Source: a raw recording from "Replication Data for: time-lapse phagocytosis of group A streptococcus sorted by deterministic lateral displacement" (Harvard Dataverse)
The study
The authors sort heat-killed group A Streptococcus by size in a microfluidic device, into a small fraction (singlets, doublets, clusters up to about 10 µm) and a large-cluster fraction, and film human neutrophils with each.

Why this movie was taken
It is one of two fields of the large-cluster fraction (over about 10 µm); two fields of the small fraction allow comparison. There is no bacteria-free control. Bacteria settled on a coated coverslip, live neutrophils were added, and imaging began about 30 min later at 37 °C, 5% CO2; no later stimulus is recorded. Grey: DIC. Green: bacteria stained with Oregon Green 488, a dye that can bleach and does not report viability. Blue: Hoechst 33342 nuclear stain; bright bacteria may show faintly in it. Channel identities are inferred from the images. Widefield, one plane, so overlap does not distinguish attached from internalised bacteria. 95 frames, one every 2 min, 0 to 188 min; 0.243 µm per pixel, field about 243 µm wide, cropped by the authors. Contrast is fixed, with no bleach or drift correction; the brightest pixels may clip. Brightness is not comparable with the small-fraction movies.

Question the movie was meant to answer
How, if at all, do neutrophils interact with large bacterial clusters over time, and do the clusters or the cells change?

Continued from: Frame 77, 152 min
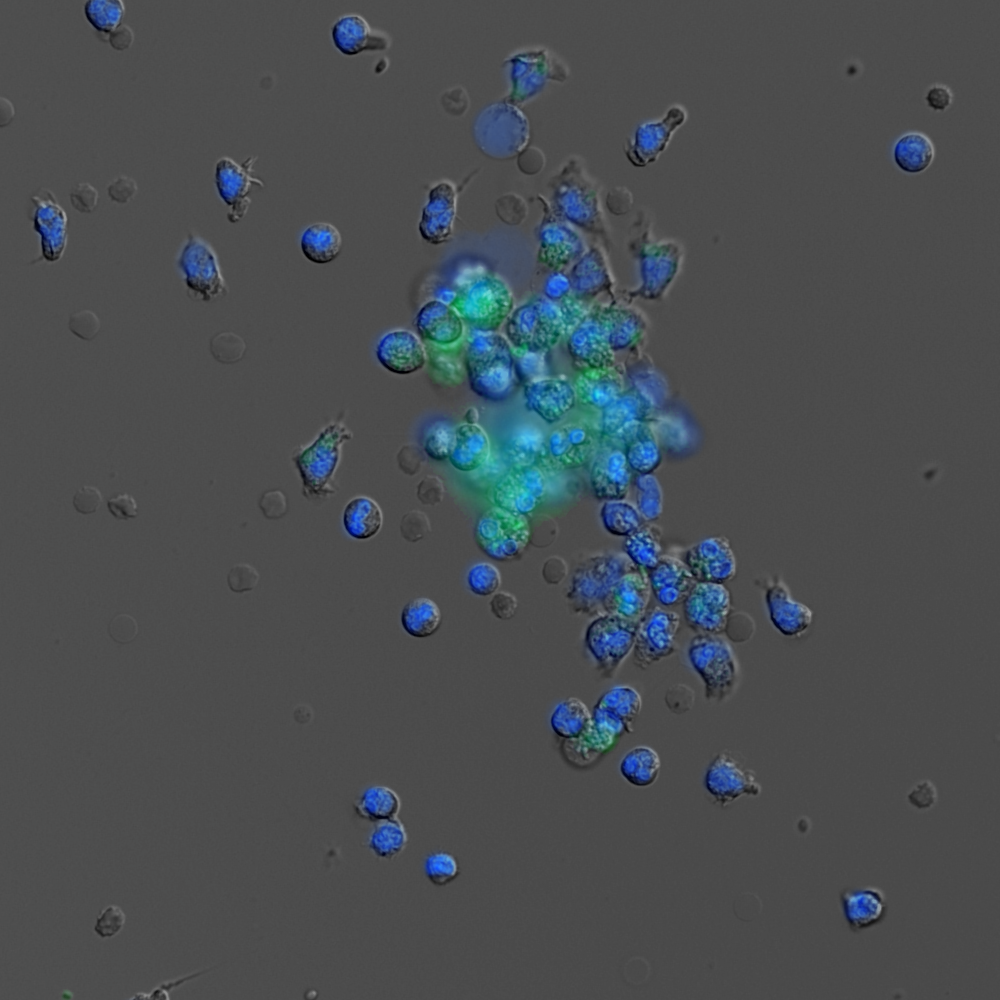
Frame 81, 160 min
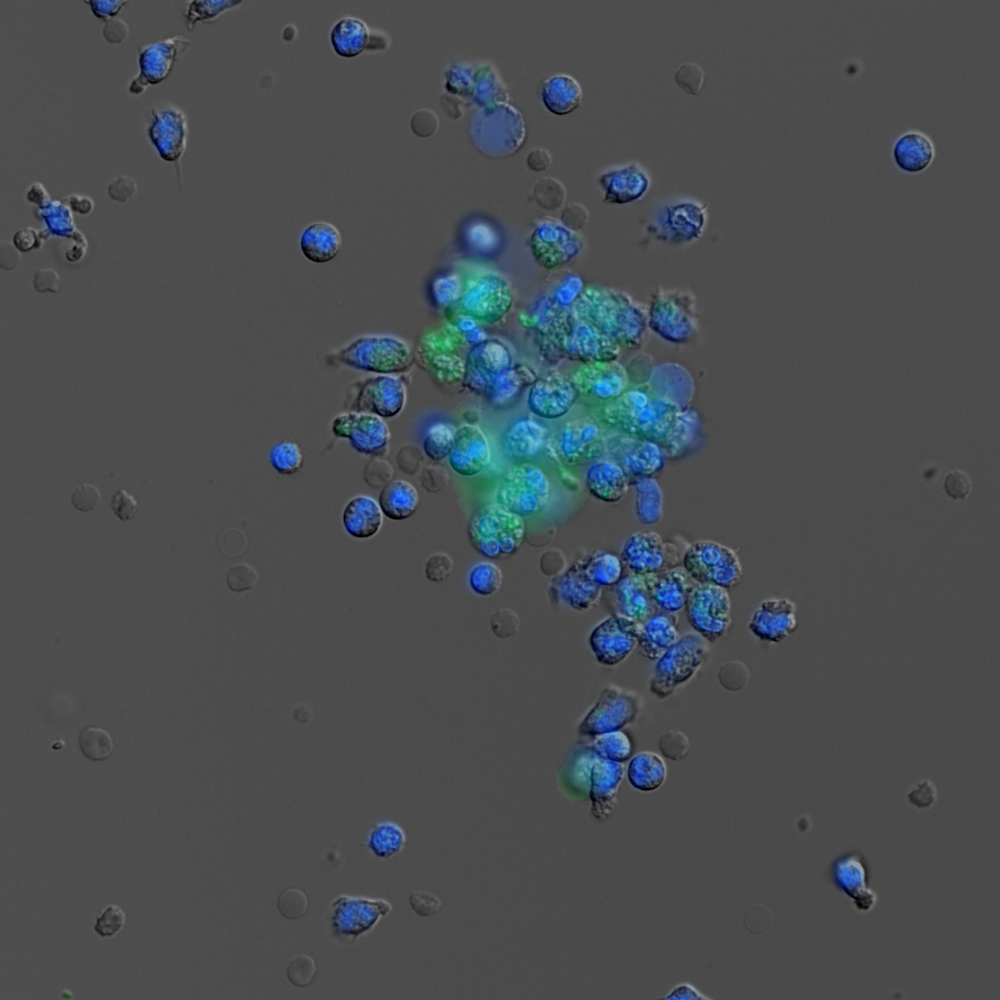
Neutrophils are reshuffling between clumps more than dispersing them. The bridging cell draws onto the smaller mass by about 156 min, leaving a clear gap, so opposing pulls probably broke its contact with the main cluster.

Below, the detached knot moves its bacterial load about 10 µm farther. One of its cells reaches a nearby round neutrophil at 154 min and stays against it, while the label blurs, probably lifted out of focus as the cells rearrange.

Escape stays partial. Ruffled cells leave the main cluster's upper edge, but the upper-right carrier is back against its flank and the left-flank carrier returns about 11 µm. The core persists, and a sharp labelled strand about 7 µm long, probably a streptococcal chain, becomes visible there.

Death is clearer from chromatin than from shape. On the right flank, the cell whose nucleus had expanded comes into focus as a smooth disc filled with diffuse Hoechst, strengthening the case for swelling death on the cluster. A free neutrophil without obvious label, still elongated at 152 min, bulges into large blebs from 154 min and keeps them at 160 min; apoptosis or reversible blebbing would fit, and it happens away from the bacteria.

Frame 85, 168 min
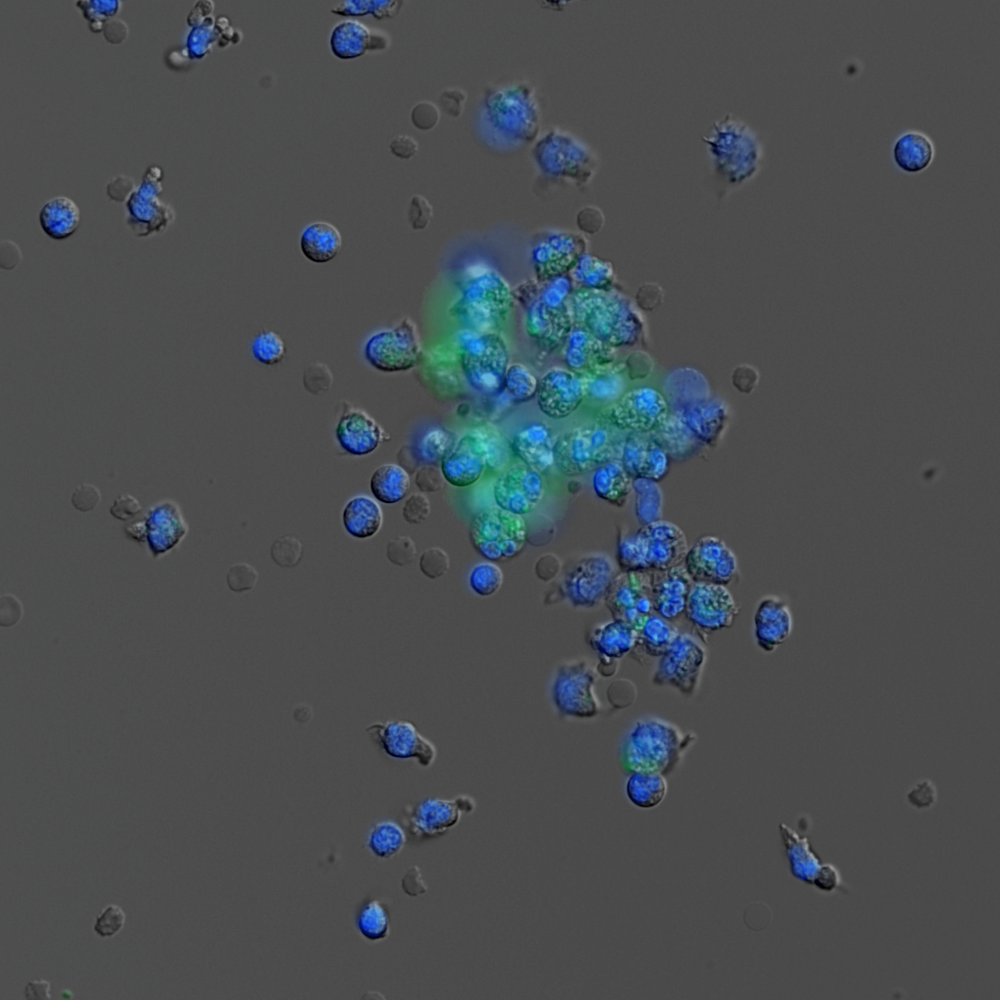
Single neutrophils now leave with small loads while others return, so exchange continues without dismantling the labelled core. From the main cluster's left flank, one of three adjacent cells crawls about 60 µm away in 8 min, with faint Oregon Green speckles. Its polarised shape and roughly 8 µm/min pace fit active crawling; its two labelled neighbours stay near the flank.

The detached knot breaks up: probably one cell without obvious label crawls away by 164 min, and a ruffled one moves off by 168 min. Most of the label comes into focus in a rounded cell that stays against its neighbour. The group departure therefore ends mainly as one carrier, although engulfment remains unproven.

At the upper edge, one neutrophil visits the labelled carrier and leaves, while another joins beside it. The smaller mass again reaches the main cluster through a smooth body with largely diffuse Hoechst. It lies where a pale cell with a compact nucleus had long sat, so it is probably that cell, dying in place.

The free cell's large blebs are gone by 166 min, leaving it smooth and round, which favours reversible blebbing or bleb loss over established apoptosis.

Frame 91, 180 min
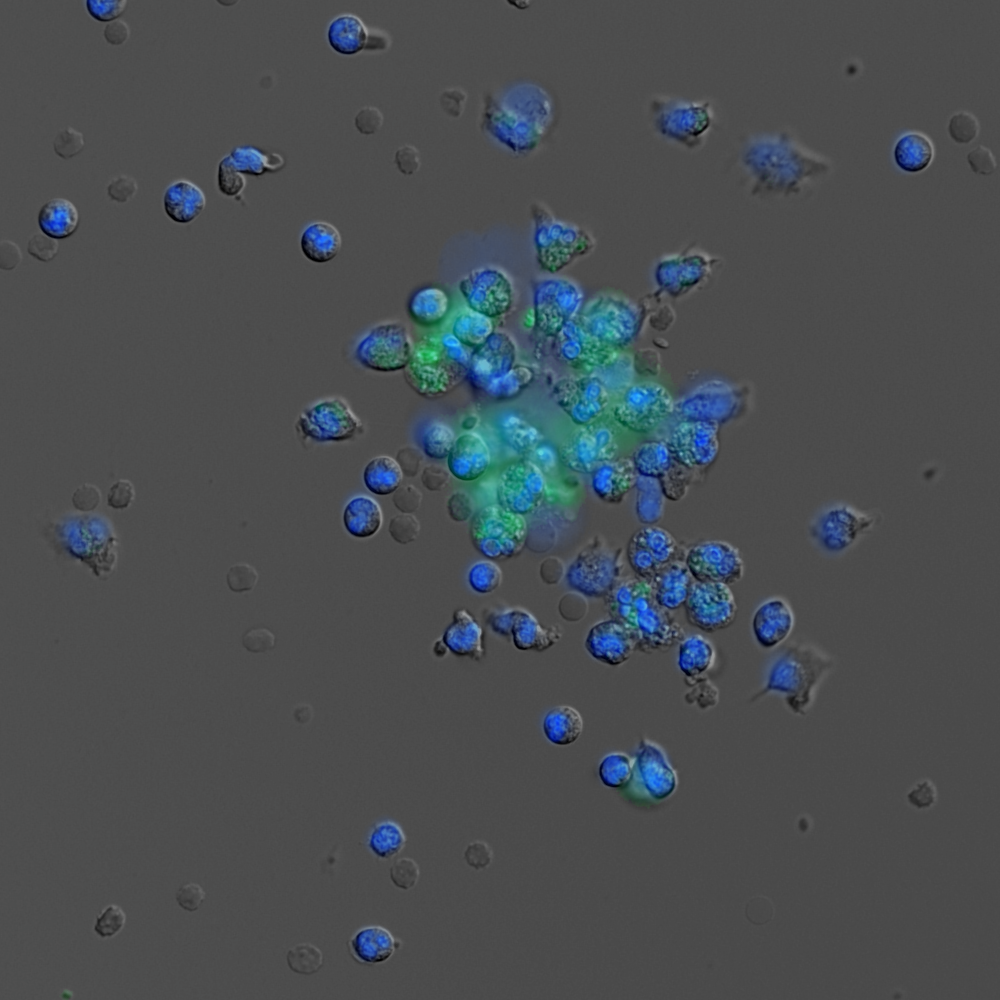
Neutrophils now gather around a bacteria-carrying cell away from the clusters, so a detached load can become a small new target. One ruffled neighbour reaches the carrier below the smaller mass by 174 min. Another neutrophil crawls in from the far side, making a tight knot by 176 min. Cues from the bacteria or the carrier probably attract them, but the gathering is brief: cells leave by 178-180 min, including the round neighbour that had sat against the carrier, and the label blurs beneath an elongated neutrophil, without proof of transfer or uptake.

Recruitment also continues nearer the masses: two cells without obvious label crawl roughly 30 and 50 µm toward them, meet at 176 min, and stop short.

At the upper-right edge, a labelled neutrophil stretches away by 176 min until its body lies about 27 µm out on a strand about 16 µm long, then sits about 14 µm back by 178 min, suggesting elastic recoil. The left flank's glow resolves into a brightly loaded cell, probably through settling, while the core persists.

A free, blebbed neutrophil moves and elongates, further evidence that blebbing need not mean death.

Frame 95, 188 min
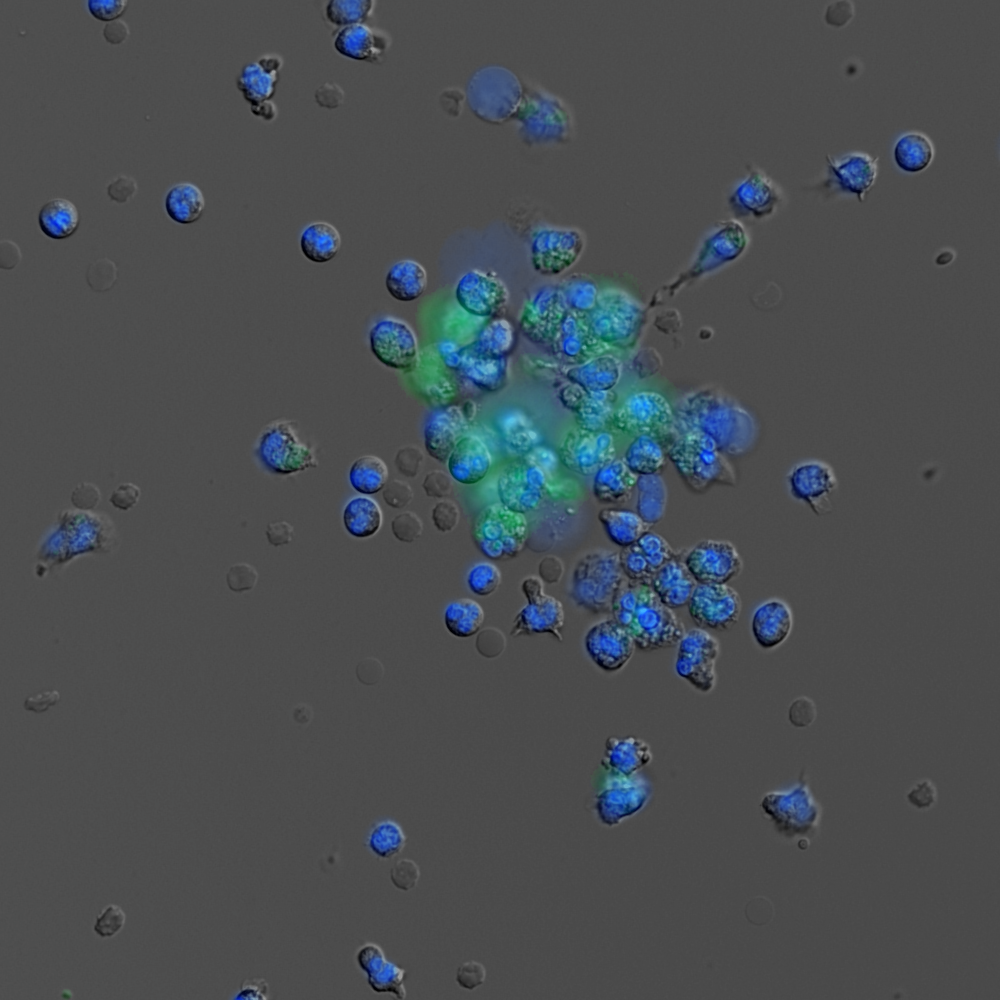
Neutrophils are still exchanging places on the bacteria, without dismantling them. An unlabelled neutrophil, probably one of the pair that met at 176 min, crawls along the smaller mass's flank, slows, and by 188 min wedges between it and the diffuse-Hoechst body bridging to the main cluster. That completes active recruitment. The smooth round cell that had left the lower carrier drifts past the same mass without joining, so some movement is flow.

Departure stays adhesion-limited: the upper-right carrier again pulls out a strand about 15 µm long by 188 min, its rear still held. The left-flank carrier moves about 13 µm outward, label at its trailing side. The bright left-flank load blurs again, so its sharpness was not stable settling.

Below, a cell beside the lower label becomes ruffled by 186 min and blebs at 188 min, which may be reversible. At the upper edge, the chromatin cloud is still about 22 µm wide, so neither flow nor visiting cells have removed it.

By 188 min, bacteria-derived label is shared among many neutrophils and a few carriers, but the labelled core persists. Killing, digestion and internalisation remain unproven, and without a control the deaths cannot be attributed to bacteria.

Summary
Neutrophils met a streptococcal cluster far too large for one cell and treated it as a shared surface. Several were already attached at 0 min. By 14 min they covered most of the main cluster and were dividing the smaller mass, probably through receptor-driven adhesion and attempted engulfment. Directed approaches suggest chemotaxis. The cell-covered masses joined by 18 min, then parted and rejoined repeatedly (68-160 min), probably through competing traction and loose anchoring, with flow contributing.

Rounded cells increasingly held speckled Oregon Green. Individual cells carried small loads away (30-40, 58-76, 114 and 160-168 min), and a knot of about four cells detached at 150-152 min. Some carriers travelled far; others lingered, returned or stayed tethered by strands, so adhesion probably limited escape. Recruitment continued to 188 min, when a blurred, labelled core remained. At least two neutrophils underwent chromatin swelling in place: one beside the cluster, which spread abruptly into a cloud at 108-110 min, and one on its right flank (about 124-150 min). Several instances of blebbing proved reversible or ambiguous.

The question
Partly. The movie clearly shows neutrophils gathering on large clusters, staying, and remodelling them: compare the exposed bacteria at 0 min with the cell-covered masses at 14 and 40 min. Oregon Green becomes distributed among many cells (40, 100 and 188 min), and carriers take small portions away (32-40, 114 and 152 min). The main cluster is not dismantled by 188 min. Cells change from crawling to rounded at the bacteria, and some probably die. Internalisation, killing and digestion are unresolved in one plane. Dimming is steep in the first 30-40 min and slow afterwards, so steady bleaching alone fits poorly; focus, spreading of the bacteria and bleaching cannot be separated. Without a bacteria-free control, the deaths cannot be attributed to bacteria, and this field alone cannot establish a size effect.

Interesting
1. A lobed nucleus beside the cluster rounds into two smooth lobes by 108 min, jumps to a wide dim cloud by 110 min, and reaches about 22 µm, still present at 188 min. A second, on the right flank, expands until Hoechst fills the cell. Both resemble stages of NET formation (PMC6138659), and human neutrophil swarms released NETs against clusters of bacteria-derived particles (PMC7184738). I am confident of the chromatin spread, unsure whether it is NETosis or lysis. The swollen cell beside the first carrier (40-188 min), never visibly engulfed, may be a related stage. Test with a membrane-impermeant dye, citrullinated histone staining, DNase and z-stacks.

2. Free nucleated cells scored as smooth and round rise from about 13% through 138 min to about 30% from 140 to 188 min. Receptor desensitisation, exhaustion, early death or light damage could explain this; the second large-cluster field shows a similar late rise. I am fairly confident of the trend, not its cause. Test with bacteria-free and reduced-light controls, then a fresh chemoattractant.

3. The detached lower load briefly draws neighbours at 174-176 min, suggesting that carriers can seed secondary swarms. This is one event, so my confidence is low. Test by tracking many carriers with and without LTB4-receptor blockade, using confocal imaging to check for load transfer.

